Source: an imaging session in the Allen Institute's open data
# Eight new pictures, one shared favourite: VIP interneurons in mouse visual cortex

A mouse saw eight photographs for the first time. If the VIP interneurons of its primary visual cortex simply announced novelty, all eight should have excited them. Instead, one picture was the favourite of 16 of the 22 recorded cells, and it still drove them strongly after an hour. Three others began about as strong and lost most of their effect. Two more, just as new, pushed the cells below their activity on a blank screen.

In this patch of cortex the VIP cells tended to act together. The picture set their level, running scaled it, and the last seconds and minutes of experience adjusted it.

## The circuit and the experiment

VIP cells are inhibitory neurons named for the vasoactive intestinal peptide they make. Other work shows that they mainly inhibit somatostatin (SST) interneurons, which inhibit pyramidal cells and also inhibit VIP cells in return. Active VIP cells can therefore release pyramidal cells from inhibition. They are recruited by locomotion (Dipoppa et al., 2018, Neuron). In the task used here, they are typically driven by novel images, suppressed by familiar ones, and ramp up when a familiar image fails to appear (Garrett et al., 2020, eLife).

The cells lay 175 µm deep, in layer 2/3 of a six-month-old male mouse, and expressed the calcium indicator GCaMP6f. An image flashed for 250 ms every 750 ms, in a series of typically 13 repeats, and then changed. Licking after a change earned water, and the first five changes were rewarded for free. About 4% of flashes were omitted. Five minutes of grey screen came before and after the hour-long task, and a repeated 30-second film ended the session.

The mouse had learned the task on other pictures. It caught 63 of 77 changes in the first 20 minutes, then all but quit, catching 2 of the remaining 220. It ran for 84% of the task, and its pupil widened gradually once it had quit.

Activity is given as the percentage rise in fluorescence above a cell's quiet level (ΔF/F), averaged over the 22 cells unless stated. Differences are in percentage points. The response to an image means activity during flashes five to ten of a series. Images are numbered from most to least effective.

## Most cells want the same picture

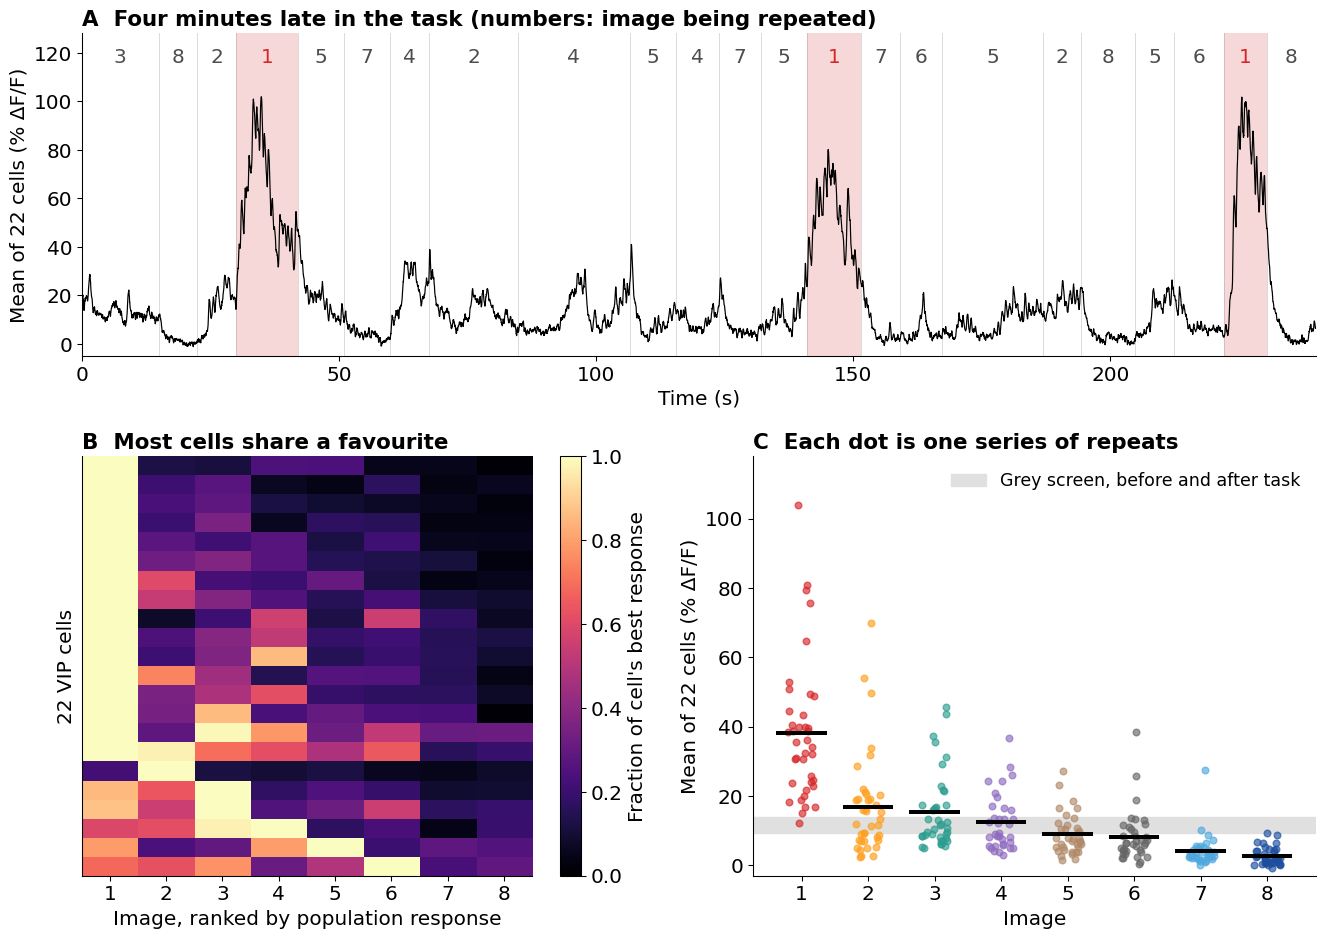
Image 1 raised the population to 38%. The runner-up reached 17%, and images 7 and 8 only 4% and 3% (panel C; panel A shows three of the largest responses). Two cells with very large signals lift these averages, but without them image 1 still led by 27% to 13%. The grey screen gave 9% before the task and 14% after it, so the weakest images were suppressive. Image 8 held 19 cells below their level on the first grey screen, and 21 below their level on the second.

Every recorded cell distinguished among the images better than shuffled labels allow, though silent cells would have gone undetected. They also agreed with each other (panel B). Sixteen preferred image 1, where independent choices would give the most popular image about five, and alternate halves of the series gave 16 and 13. Twenty cells were least active for image 7 or 8.

Behaviour did not create this ranking. The mouse ran at 31 cm/s during image 1 and 32 cm/s during image 8, with nearly the same pupil size. The image and its repeat count predicted 36% of the flash-to-flash variance in held-out stretches of the task. Running, pupil, licking, gaze and brain movement together predicted about 9%. Stray background light cannot explain it either: the difference between images 1 and 8 was more than ten times larger in the cell bodies than in the tissue around them.

The likely cause is that neighbouring VIP cells look at the same part of the screen and share inputs. VIP cells are known to favour low contrast and to be suppressed by high contrast, the reverse of SST cells (Millman et al., 2020, eLife). One guess is that image 1 put weak structure in this region, while images 7 and 8 put strong structure there and recruited SST inhibition. The pictures were not available to test this. Another patch of cortex might well have another favourite.

## The response builds over four seconds

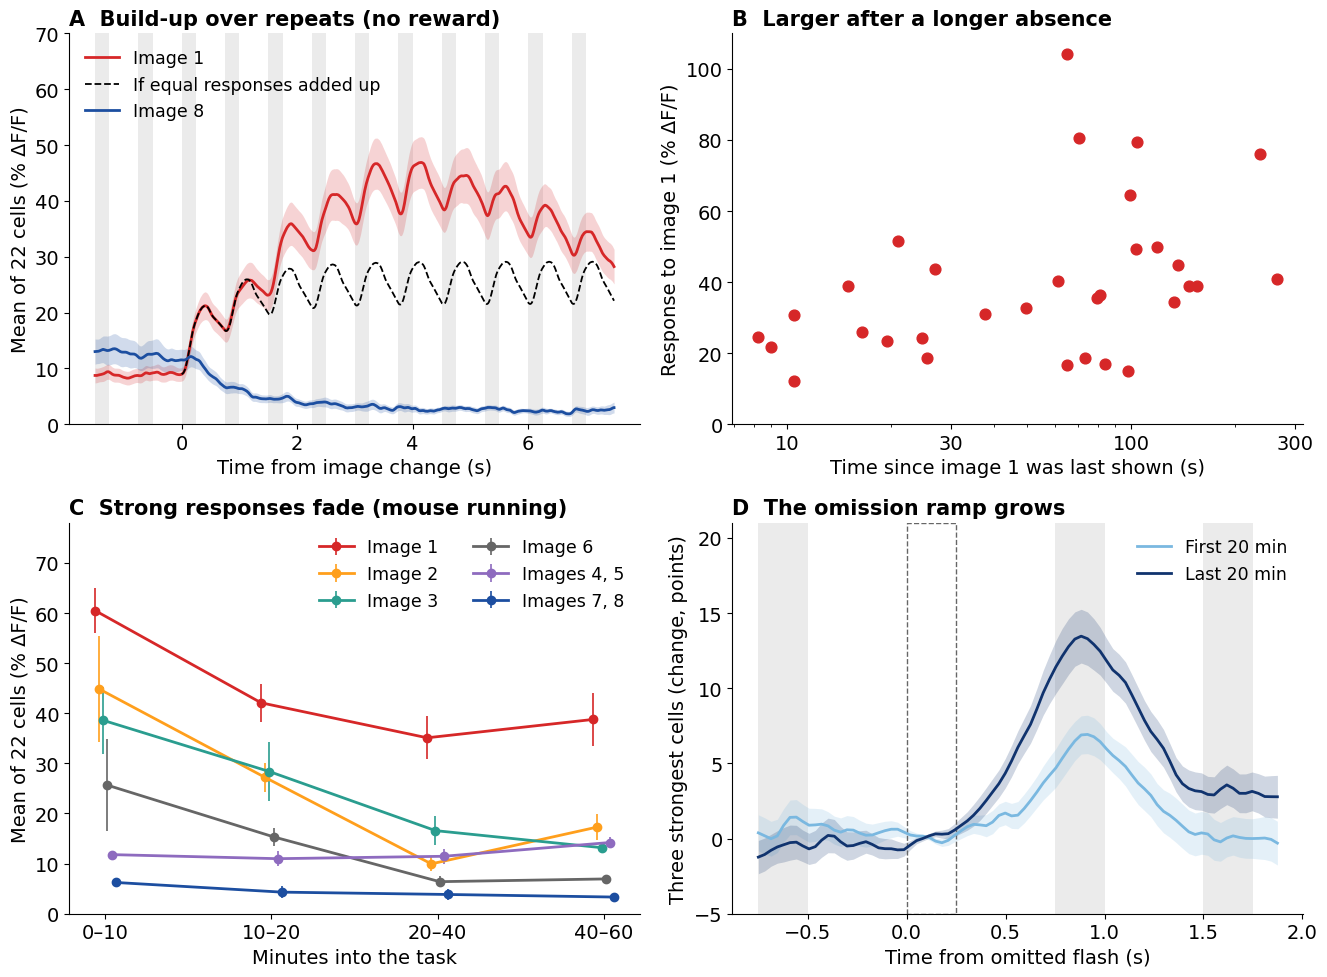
The population was not most active when its favourite first appeared (panel A; grey bars mark flashes, and shading is the standard error). Image 1 had 32 unrewarded series, 29 of them after the mouse had quit. In these, activity went from 9% before the change to 18% on the first flash and 43% on flashes five to seven. It grew in 31 of the 32 series, then sagged to 32% by the tenth flash. Running speed stayed flat. Images 2 to 4 grew more modestly, by about 4–6 points, while activity sank under images 6 to 8. A change of image as such added little: the jump at a changed flash averaged 2.7 points, against 1.1 at the repeat before it.

Calcium signals linger, so some growth is inevitable. When image 1 gave way to a weak image, fluorescence decayed with a time constant of about 0.8 s. Equal responses piling up with that decay would reach 16 points above the starting level. The cells reached 33, twice as much (95% interval 1.5 to 2.9 times).

The jump in fluorescence at each flash did not grow. It went from 11 points to 8, while the floor between flashes rose. Firing inferred from the signal roughly tripled, rising both at the flashes and between them. The indicator responds disproportionately to dense firing, however, so the growth in spikes may be smaller than it looks.

VIP cells are known to sensitize over seconds of continuous stimulation while most SST cells depress (Heintz et al., 2022, Nature Communications). Waning SST inhibition is thus a plausible mechanism. If so, its effect here carried across half-second blanks.

## The cells carry a trace of recent pictures

Recent exposure weakened the response. When image 1 returned within a minute of its last showing, it drew 29% (13 series). After a longer absence it drew 46% (19 series; panel B). The rank correlation with time away was 0.44, and it survived allowance for running, pupil and time in the session. This pattern was found by exploration, but it recurred more weakly in the other seven images pooled (0.23 over 199 series, p = 0.001). It was clear for images 2 and 4 and absent for images 3, 5 and 6.

On first encounter, images 2, 3 and 6 drew 54%, 46% and 38%, comparable to the 40% of image 1. The other four drew only 4–8%. Most early series began with a drink, which lowered activity, but even while the mouse ran those four reached only 8–12%.

Across the hour, the strong responses faded (panel C, which counts flashes from the fifth onward with the mouse running and not licking). Between the first ten and the last twenty minutes, images 2, 3 and 6 fell from 45%, 39% and 26% to 17%, 13% and 7%. Image 1 fell from 60% to 39%, though each early value rests on only three to five series. The favourite thus lost about a third of its effect and its rivals about two-thirds, so it stood out more as time passed. Eleven cells preferred it while the mouse worked, and 16 afterwards.

Bleaching or loss of focus should have weakened all responses alike, yet images 4 and 5 held steady, at 12% early and 14% late. Quitting the task cannot be the whole explanation, because images 3 and 6 were already fading while the mouse worked; the trend for image 2 was less certain. However, all three first appeared within the opening minute, when arousal may have inflated them.

Because other pictures filled the intervals, the trace is probably specific to the image. Adaptation of the excitatory inputs that carry each picture would produce this. Whether the hour-long fading is the start of lasting familiarity cannot be told from one day.

## A minority already ramps when a flash is missing

Omission responses are mainly associated with familiar images, and the population here rose by only 0.9 points during the gap. That average hides a split. Nine cells climbed reliably across 165 omissions, three of them by 4–8 points. Three other cells declined, probably just as calcium from the last flash decayed. The strongest three peaked 0.1–0.2 s after the next image arrived and then fell.

Their average ramp grew from 3.7 points in the first 20 minutes to 9.8 in the last 20 (panel D). One cell supplied most of this, going from 2 points to 15. The second went from 6 to 10, and the third barely changed. Running and the preceding activity level did not account for the growth. It is tempting to see the familiar-image pattern emerging within the first hour. But the growth cannot be separated from the widening pupil, and the non-ramping cells shifted in the same direction.

The ramp need not be a prediction error. These cells may simply escape from image-driven inhibition when the grey lasts longer than usual, until the next image restores it.

## Running scales the response, and drinking interrupts it

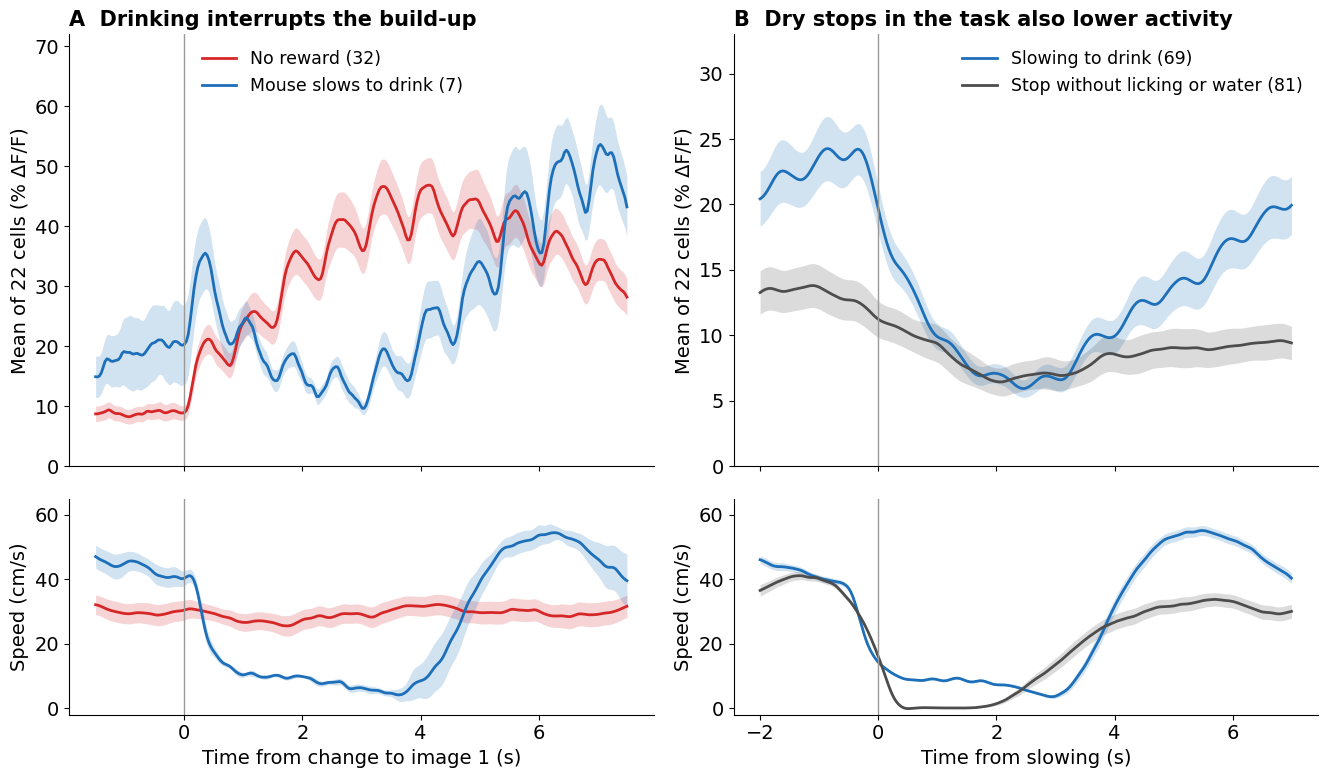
Running explained little variance overall, partly because the mouse seldom stood still. When it did, the effect was large. For the same images, away from any licking, activity averaged 5% at rest and 14% during running, and 21 of 22 cells were higher with running. Each image's response grew two- to fourfold, and the profile across images barely changed (correlation 0.97). Running acted roughly as a multiplier. It could not rescue image 8, which reached only 3%.

This mattered most when the mouse succeeded, because it slowed almost to a stop to drink. Across 70 rewarded changes, activity fell from 22% to 6% about three seconds later, with a reliable fall in 21 cells. Even image 1 could not overcome this (panel A). At three seconds it drew 14% in the seven rewarded series, against 40% in the unrewarded ones. As the mouse set off again, activity climbed to 47%, as though the build-up had been postponed.

Reward activates most VIP cells across the cortex in mice learning an auditory task (Szadai et al., 2022, eLife). No such net activation appeared here, though a small one could be hidden. Nor is there a clear need to invoke inhibition by reward. During the task, 81 stops without licking or water brought the cells to a similar floor, 6.9% against 6.5%, though more slowly and from a lower start (panel B). The 25 stops on the grey screen or during the film brought no clear fall, so the effect may depend on what the cells are seeing.

The probable mechanism is withdrawal of the drive that accompanies locomotion, which other work attributes partly to acetylcholine. One consequence is that these cells were near their quietest in the seconds after a correct decision.

## The population rises and falls together

The same picture could produce very different outcomes. Unrewarded series of image 1 ranged from 12% to 104%. Activity just before the image arrived predicted the size of the response (rank correlation 0.63). Some of this was carried over from the previous picture: image 1 drew 27% after the two suppressive images and 44% after the rest.

After allowing for image, repeat count, slow trends and measured behaviour, all 231 cell pairs still fluctuated together. Their median correlation was 0.31, against zero for time-shifted traces. One common fluctuation carried about 35% of the remaining variance and the next only 7%, so there was little sign of competing groups. The common signal lost half its self-similarity in about 2.5 s.

Pairs within about 100 µm were more alike than pairs over 250 µm apart, at 0.38 against 0.24. Inferred firing events gave a lower median correlation, 0.15, with the same dependence on distance.

VIP cells can recruit one another through acetylcholine (work discussed by Granger et al., 2020, eLife), and they can also help each other by silencing shared SST cells. Either loop could contribute to the common preference, the build-up and the variable size. Shared input from pyramidal cells, or an unmeasured arousal signal, would fit equally well.

## Three cells go their own way

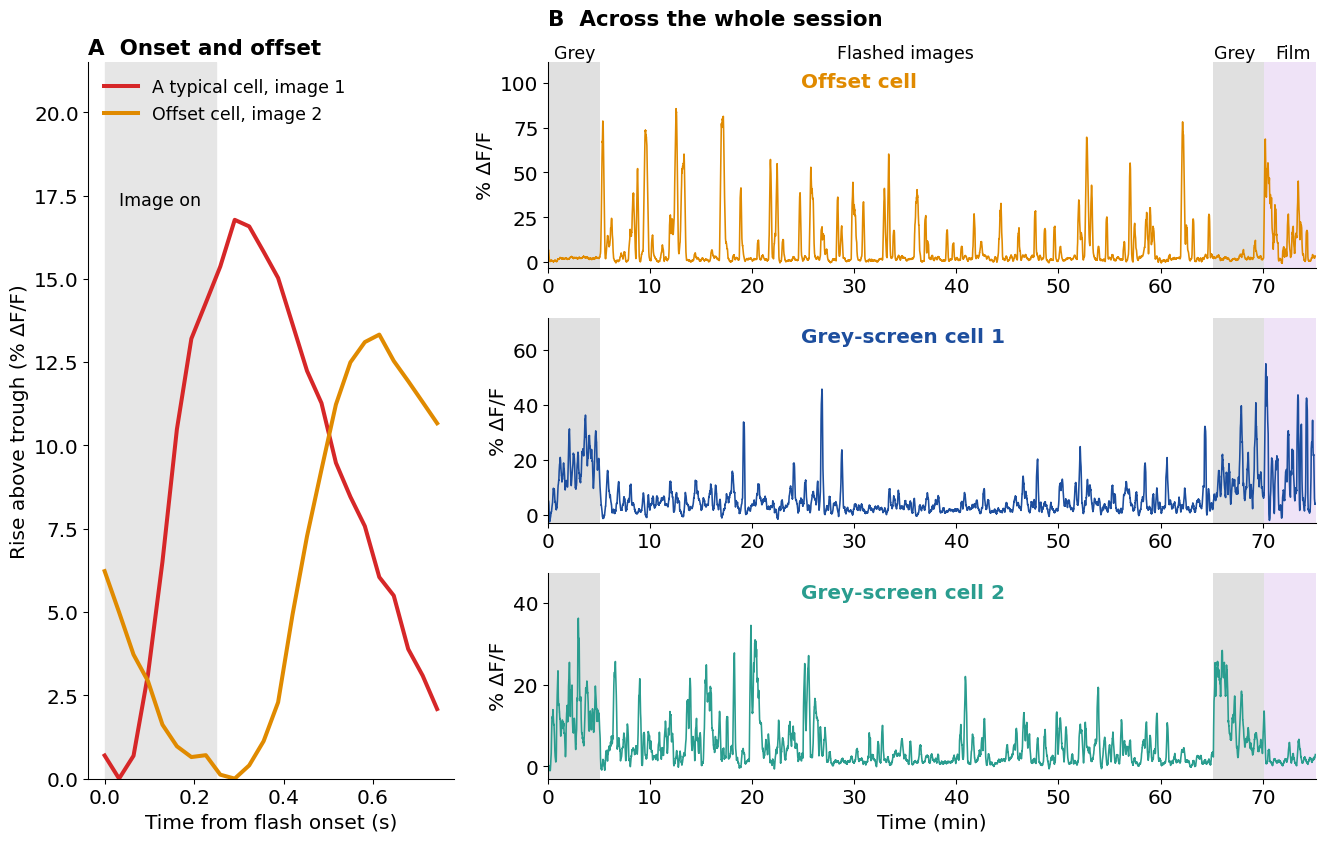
One cell responded to the end of a picture. It was highly selective for image 2, reaching 41% against at most 9% for the rest. Most cells rose fastest 0.1–0.2 s after an image appeared. This one kept falling while the image was on and rose fastest about 170 ms after it vanished (panel A). When the flash was omitted, the rise was missing too, so the cell followed the picture rather than the rhythm. It may receive input tuned to that image's disappearance, or rebound from selective inhibition.

Two other cells preferred the blank screen to all eight images (panel B). They averaged 12–18% in the grey periods and only 4–5% during the task. One switched on about six seconds after the final flash. It went from 1% in the task's last minute to 22% in the next, then subsided over three minutes. That delay is far longer than an omission, and suggests slow release from suppression, although it was seen only once.

These three were among the four cells least tied to the common fluctuation. They could belong to different VIP subtypes, but nothing here identifies them.

## The film quiets most of the population

The film excited the population only briefly. Its first five seconds drew 45%, with 18 cells above their grey-screen level, but over the whole first pass only eight were above it. The nine later passes drew 4–10%. Comparing running periods alone, those passes roughly halved activity relative to the preceding grey screen, from 14% to 6.5%, and 19 cells were lower. The offset cell and one of the grey-screen cells were among the three that stayed active.

This film thus resembled the suppressive images more than the favourite. Sustained recruitment of SST cells is a reasonable guess. The opening burst, seen once, could reflect either new content or the abrupt end of five minutes of grey.

## What this suggests

These are 22 cells in one mouse, with no record of their SST or pyramidal partners and no familiar images for comparison. Within those limits, novelty alone was not enough to engage them. They were most active when a suitable picture was still new or had been absent for a while, and then repeated for a few seconds while the mouse ran. If they disinhibit their neighbours as VIP cells do elsewhere, that release would be specific to certain scenes, and strongest well after the moment for reporting a change has passed.

